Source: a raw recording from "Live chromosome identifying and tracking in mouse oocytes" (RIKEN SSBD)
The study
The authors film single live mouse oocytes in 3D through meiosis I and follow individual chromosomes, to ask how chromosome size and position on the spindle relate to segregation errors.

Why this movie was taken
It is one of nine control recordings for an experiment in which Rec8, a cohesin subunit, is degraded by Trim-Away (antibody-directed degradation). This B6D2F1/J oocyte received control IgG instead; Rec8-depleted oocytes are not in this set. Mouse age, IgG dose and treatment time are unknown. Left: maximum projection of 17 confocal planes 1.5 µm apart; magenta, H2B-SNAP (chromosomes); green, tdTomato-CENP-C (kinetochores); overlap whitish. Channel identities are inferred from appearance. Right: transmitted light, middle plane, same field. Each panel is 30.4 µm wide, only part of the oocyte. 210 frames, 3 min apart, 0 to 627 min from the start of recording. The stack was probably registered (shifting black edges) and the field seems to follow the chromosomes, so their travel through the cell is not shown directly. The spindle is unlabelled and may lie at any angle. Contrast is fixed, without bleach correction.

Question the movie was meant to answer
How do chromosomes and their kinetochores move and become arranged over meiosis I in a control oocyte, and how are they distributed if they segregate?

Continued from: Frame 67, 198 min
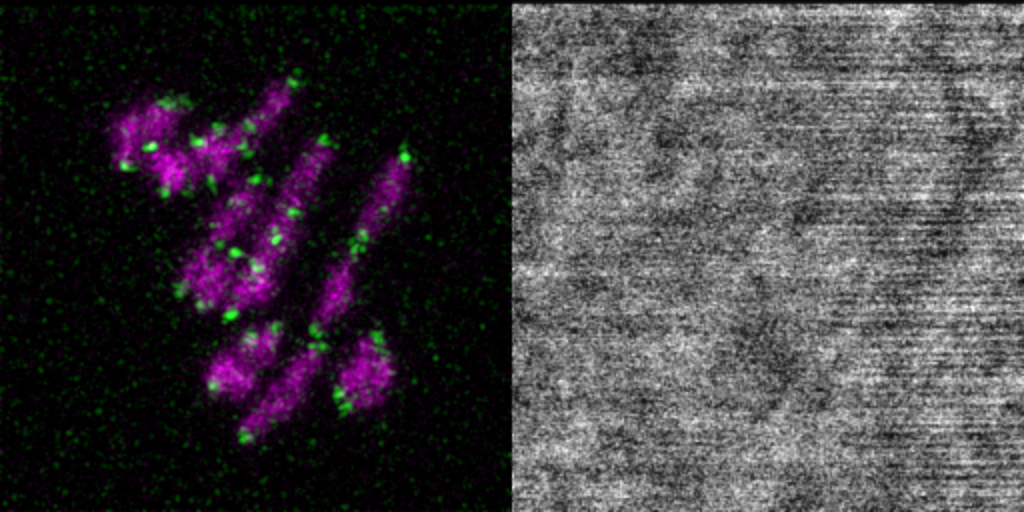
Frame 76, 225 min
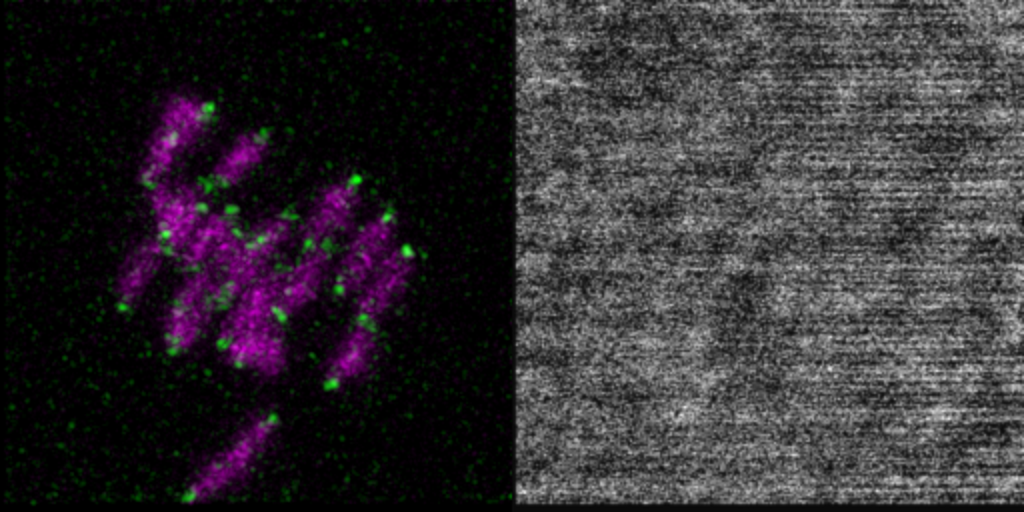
The oocyte is drawing most of its bivalents into one belt, so alignment along the spindle axis is catching up with orientation. The low right body first elongates along the shared axis by 201–204 min, with CENP-C at both ends. The right-hand end-to-end chain then gives way to bodies lying side by side by 207–210 min, and the upper-left cluster opens into parallel bodies by 216 min. The elongated low body joins the right flank by 219 min, while the rounded low body enters the central group between 216 and 222 min. By 225 min the belt runs across the bivalents' shared axis, though it is still several micrometres deep. Kinetochore pulls and sliding along spindle microtubules probably drive this.

One bivalent, the lowest member of the former chain, is left behind. It stays about 7 µm long with CENP-C at its two ends, yet lies farther from the belt than before. This suggests bipolar attachment and tension without congression, although overlapping bivalents remain possible. Its persistence weakens the earlier argument that a 6–7 µm length implies two bodies. Homologues appear to remain joined.

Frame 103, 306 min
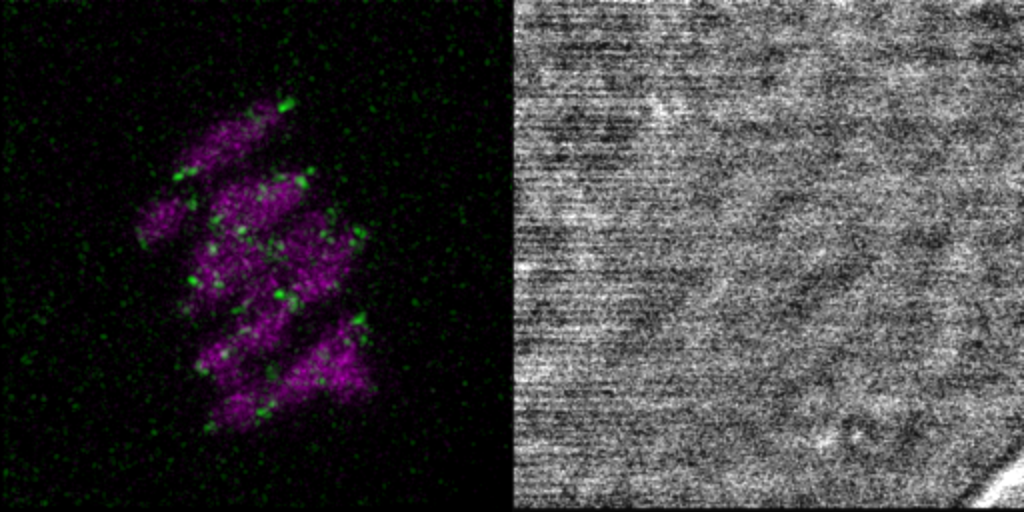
The oocyte is bringing its bivalents into a tighter metaphase-like belt, and the straggler is rescued. That bivalent approaches by 240 min and reaches the lower belt by 252 min, so its bipolar-looking arrangement did not prevent late congression. Another elongated body stands off towards the upper pole by 264 min, with CENP-C at both ends, and is back at the belt's end by 294–306 min. Bivalents thus still make excursions along the spindle, probably as kinetochore pulls and microtubule sliding shift in balance. The end-to-end columns seen until about 288 min then largely give way to side-by-side bodies, although one compact body remains offset and homologues stay joined.

The bivalents' shared axis holds steady to about 265 min and then turns by roughly 20°, gradually and together, suggesting that the spindle or whole oocyte rotates. A curved edge, probably the oocyte surface, enters the transmitted view by 306 min, about 9 µm from the nearest chromosomes. Because the field follows them, this could mark spindle migration toward the cortex, but the edge lies alongside the belt, not beyond a pole.

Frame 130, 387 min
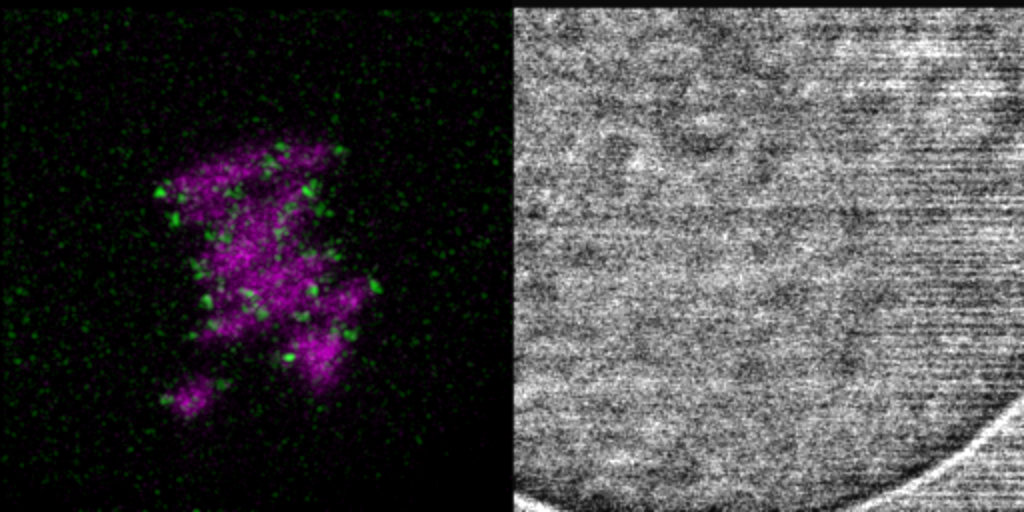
The oocyte is holding its bivalents in a metaphase-like belt that is better ordered but still active, with no homologue separation. The offset compact body merges into the rows by 333 min, and by 360–372 min nearly all bivalents lie in parallel rows, with much of the CENP-C towards the two pole-facing sides. Some rows approach 10 µm and have internal foci, so they probably contain staggered bivalents. By 387 min the central group is denser and narrower, perhaps from tighter alignment or a changed viewing angle.

A small body lies poleward of the lower belt three times: at about 312–324 min, again at 345–360 min, and from 378 to 387 min, when its foci are about 3.5 µm apart. Between these it is indistinguishable from the bottom rows, including at 372 min. If it is one bivalent, it is making repeated excursions despite apparent biorientation, although different bivalents could take turns.

The shared axis turns another 15° or so, and the nearest oocyte edge is now about 7 µm away. This fits slow cortical approach, but the edge still faces the belt's end, so pole-first migration is not demonstrated.

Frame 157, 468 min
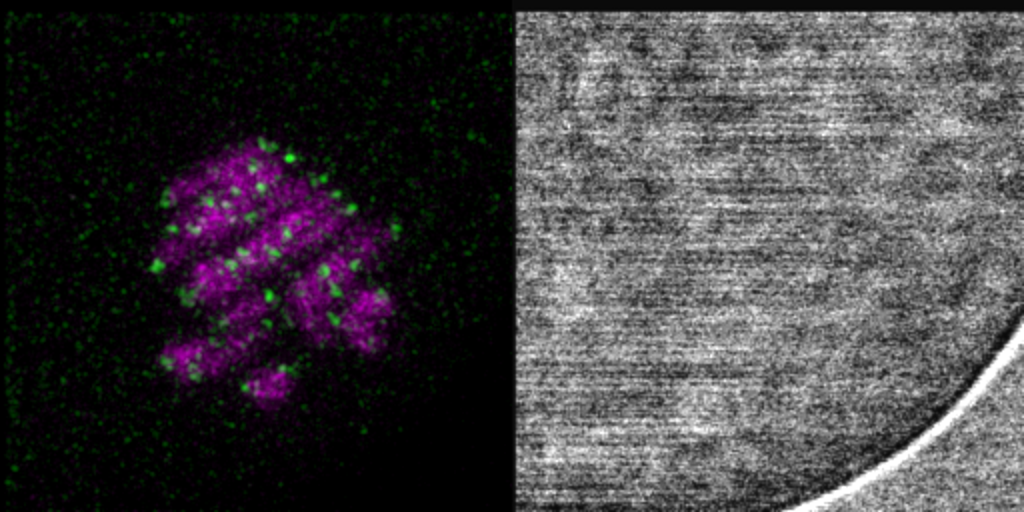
The oocyte remains in metaphase I more than 7.5 hours after envelope breakdown, with bivalents well oriented but still shifting along the spindle. The dense centre opens into parallel rows at 393–396 min, closes again at 399–402 min, and shows rows in most frames from about 414 min, so its narrowing was a passing arrangement or viewing angle, not lasting tightening. The body lying poleward at 387 min drifts along the belt's lower end and probably rejoins it by 405–408 min. A similar small body stands at the lower end from 426 min, with CENP-C about 3 µm apart along the shared axis, as expected for a bioriented bivalent.

The lower belt opens into two groups by 456 min, with CENP-C on both sides of the gap. This is probably staggering of whole bivalents, not anaphase: the upper rows stay continuous and the gap partly closes by 468 min. Homologues therefore appear to remain joined, consistent with intact Rec8 and separase still restrained.

The shared axis stops turning as it had and drifts slightly back, by 10° or less. The oocyte edge, now roughly 6 µm away, still faces the belt's end and lies nearly parallel to that axis.

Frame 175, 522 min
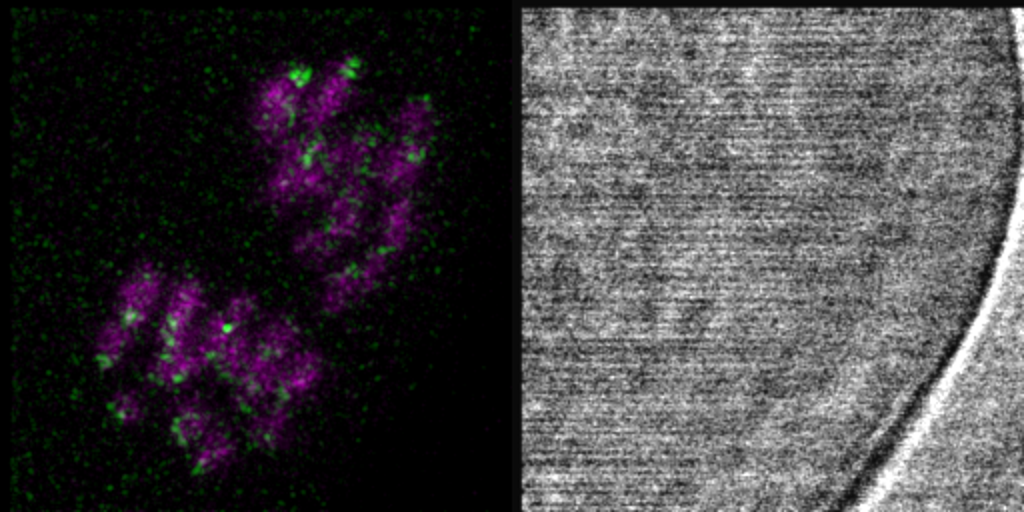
The oocyte enters anaphase I between 516 and 522 min, about 8.5 hours after envelope breakdown. Before this, the lower gap closes and the outlying body rejoins by about 504 min, giving one dense mass that lasts to 516 min. The bivalents' shared axis also swings back by some 20–25° between 468 and 492 min, close to its orientation before 270 min, so the spindle or whole oocyte is still rotating. At 519 min the mass opens and lengthens, and by 522 min it has split in two. This abruptness, after hours of shifting without separation, fits near-synchronous Rec8 cleavage along the arms once APC/C activation releases separase. Microtubules can then pull the homologues apart.

By 522 min the group centres are 13–14 µm apart along the bivalents' shared axis, supporting their biorientation. CENP-C foci lead the chromatin by about 1 µm on the outer side of each group, while arms trail inward. The groups carry nearly equal H2B, within about 5%, and no obvious laggard lies between them, but overlap prevents confirming 20 chromosomes in each.

One group lies only about 4 µm from the oocyte edge, yet the separation axis runs at a shallow angle to that edge, roughly 15°. No polar body is visible, so which group will be expelled is undecided.

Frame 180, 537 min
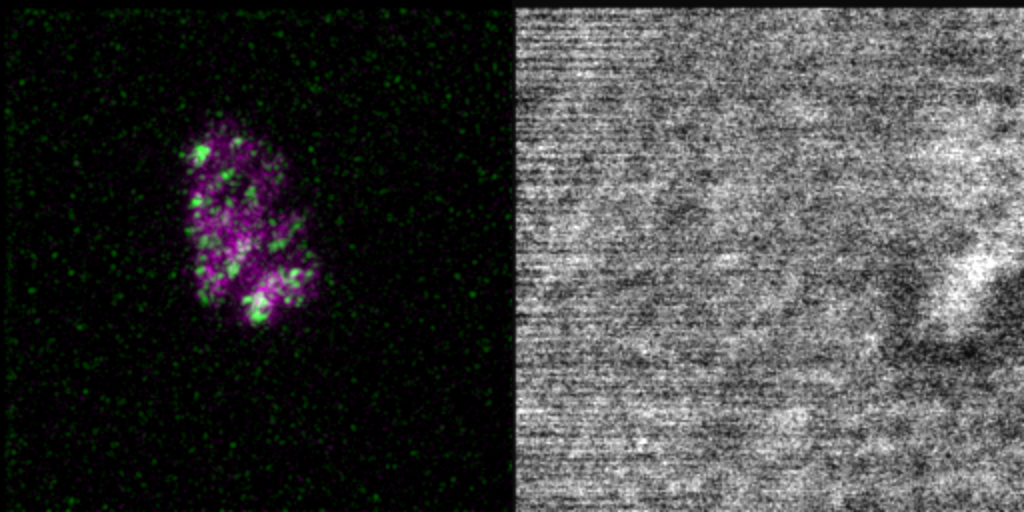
The oocyte is moving from anaphase I into asymmetric cytokinesis, and very probably extruding its first polar body. By 525 min its smooth edge folds into a cleft beside the gap between the chromosome groups, as expected if the spindle midzone directs RhoA to build a contractile actomyosin ring there. The cortex-side group lies in the bulging portion, so it is probably the set being expelled; completed abscission is not visible. In other mouse oocytes the membrane likewise protrudes only after anaphase onset, as Cdk1 inactivation triggers actin that drives the spindle into the cortex (PMC6168559).

Group centres go from 13–14 µm to at least 19 µm apart by 525 min and at least 25 µm by 531 min, probably through spindle elongation; both are lower limits because the field cuts the groups. Their axis also appears to swing toward the oocyte edge by 20° or more. The cortex-side group then leaves the field, so equal segregation cannot be checked.

The presumably retained group narrows from about 12 to 8 µm. CENP-C along its chromatin rises by well over half by 528–531 min, before most of this compaction and without a matching rise in H2B. Tagged CENP-C probably binds chromatin more as Cdk1 activity falls, although depth or packing could contribute. No laggard is apparent while both groups remain in view.

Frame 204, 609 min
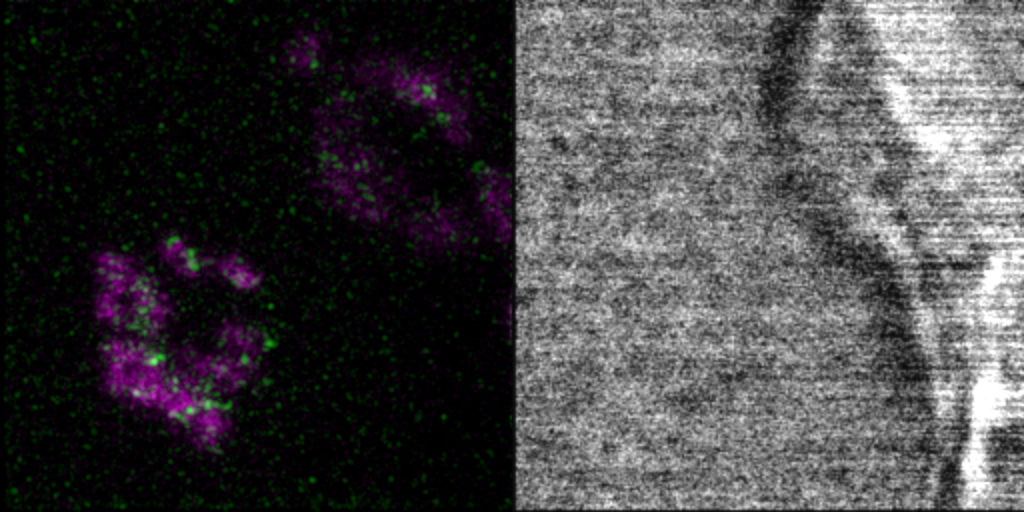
The oocyte first gathers its retained chromosomes, as expected in telophase I, then loosens them again, probably while entering prometaphase II. In mouse oocytes, Cdk1–cyclin B recovers without an intervening S phase and a second spindle forms. The retained set shrinks to a band about 9–10 µm long by 549–561 min, bows into a C by 573–585 min, broadens by 597 min and opens from 600–603 min into a ring of about 10 × 13 µm by 609 min. New microtubules may be pushing the chromosomes outward, with the ring seen roughly end-on. The last step coincides with a field shift, so a changed view may contribute.

CENP-C on the retained chromatin stays high while the set is compact, then falls by nearly half between 591 and 603 min, just as the ring opens, while total H2B in the set changes little. Bleaching or depth alone would not readily do this; CENP-C probably unbinds from chromatin as Cdk1 activity returns. H2B only looks fainter because the same chromatin is spread over more area. Compact foci remain, so kinetochores need not be lost.

The other set re-enters the field from 597 min and is a fainter, partly cropped ring about 18 µm away by 609 min. The oocyte edge passes between them, supporting first polar body extrusion, though not proving abscission. Small retained bodies carry CENP-C, but neither intact sister pairs nor equal segregation can be confirmed.

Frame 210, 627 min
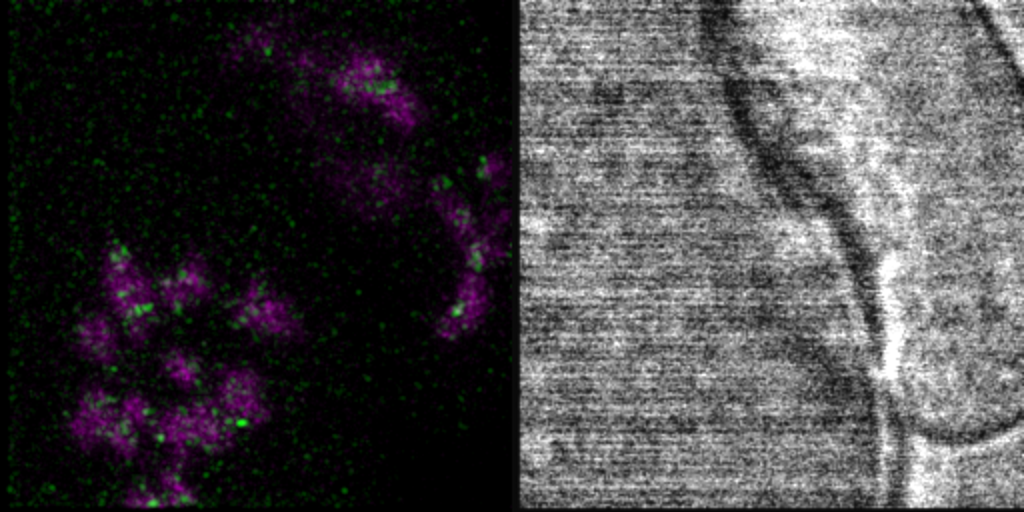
The oocyte continues to spread its retained chromosomes, strengthening the reading that it has entered prometaphase II. The ring expands from about 10 × 13 to roughly 14 × 17 µm, mostly by 615 min, while its left side breaks. By 621–627 min it has become about ten scattered clumps, one near the centre. Microtubules assembling into a second spindle could push chromosomes apart this way, although turning of the set may contribute. There is no metaphase II plate by the end of recording.

The polar body now shows a rounded outline pressed against the oocyte edge, with its own chromosomes in arcs on its side. This strengthens the case for completed extrusion, although a sharper focal plane helps reveal the outline and abscission remains unresolved.

CENP-C foci remain on many clumps in both cells. With 20 sister pairs expected in each, most clumps must contain several chromosomes, so this control oocyte shows meiosis I division without an obvious laggard, but not verified equal segregation.

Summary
Over 627 min this oocyte resumed meiosis, aligned its bivalents slowly, divided and probably extruded a polar body. Chiasmata and arm cohesin link homologues, letting opposite kinetochore pulls create tension until separase cuts Rec8.

- 3–9 min: The nucleolus disappeared and chromatin collapsed inward, very probably with envelope breakdown.
- To about 114 min: Condensation and probable microtubule forces resolved the mass into roughly 17–19 scattered bodies, many with CENP-C facing inward.
- 123–198 min: Most bivalents came to share one axis, with CENP-C near opposite ends.
- 207–306 min: They gathered into a deep belt, including a late straggler.
- To 516 min: The belt persisted with whole-bivalent excursions, while its axis turned one way by about 35°, then mostly back, and the nearest oocyte edge came closer.
- 516–522 min: Two chromosome groups separated abruptly, and from 525 min the surface folded between them.
- 525–627 min: The retained set compacted while its CENP-C rose, then dispersed from about 600 min as CENP-C fell, probably in prometaphase II.

The spindle, Rec8 and kinase or protease activity were not visible, so these mechanisms are inferred.

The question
The movie answers this partly. Arrangement is clearest: scattered bodies (63 min) begin to share an axis (150 min), with CENP-C near opposite ends of many, and form a deep, imperfect belt (387 min). Orientation precedes alignment, and some bivalents leave and rejoin the belt. Individual paths are only partly traceable because bodies touch and overlap.

Segregation is visible at 516–531 min: at 522 min two groups with nearly equal H2B (within about 5%) part along the bivalents' axis, CENP-C leading, without an obvious laggard. At 627 min one set lies in the oocyte and one in the presumed polar body. Cropping, overlap and dimming prevent counting 20 per side or excluding sister separation. Without Rec8-depleted oocytes, no treatment effect can be judged.

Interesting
1. Bioriented-looking bivalents make excursions. The straggler at 225–252 min and a small body off the lower belt at about 312–324, 345–360 and 378–402 min lie away from the rest, with CENP-C at opposite ends of the straggler and, at 387 min, of the small body. Attachments may be stretched but unequal or unstable. The displacement is clear; the cause and single-bivalent identity are moderately uncertain. Labelled microtubules, 3D tracking and cold-stable fibre assays would test this.

2. Division begins at a shallow angle to the cortex. The nearest edge faces the belt's end before anaphase, the groups first part at roughly 15° to the edge, and the separation axis swings toward the edge during 522–531 min. Anaphase elongation and cortical contact may complete spindle orientation; in other mouse oocytes a post-anaphase, actin-driven movement pushes the spindle into the cortex (PMC6168559). Confidence is moderate, as registration and viewing angle could mislead. Wider 3D imaging with spindle and actin markers, plus acute actin disruption, would test it.

3. CENP-C on chromatin rises between the divisions. On the retained set it increases by well over half within about 10 min of anaphase onset, and falls by nearly half at 591–603 min as the chromosomes disperse, while H2B changes little. Two other control oocytes of this set do the same. Binding may follow Cdk1 activity. The change is well supported, the cause is a guess; a Cdk1 sensor and photobleaching recovery of CENP-C would test it.

4. The expelled chromosomes may also disperse. At 609–627 min they form a ring, then arcs, while the retained set opens. The polar body may briefly keep M-phase activity and microtubules. Confidence is low, since cropping and tilt matter. A Cdk1 sensor and tubulin label in both cells would test it.

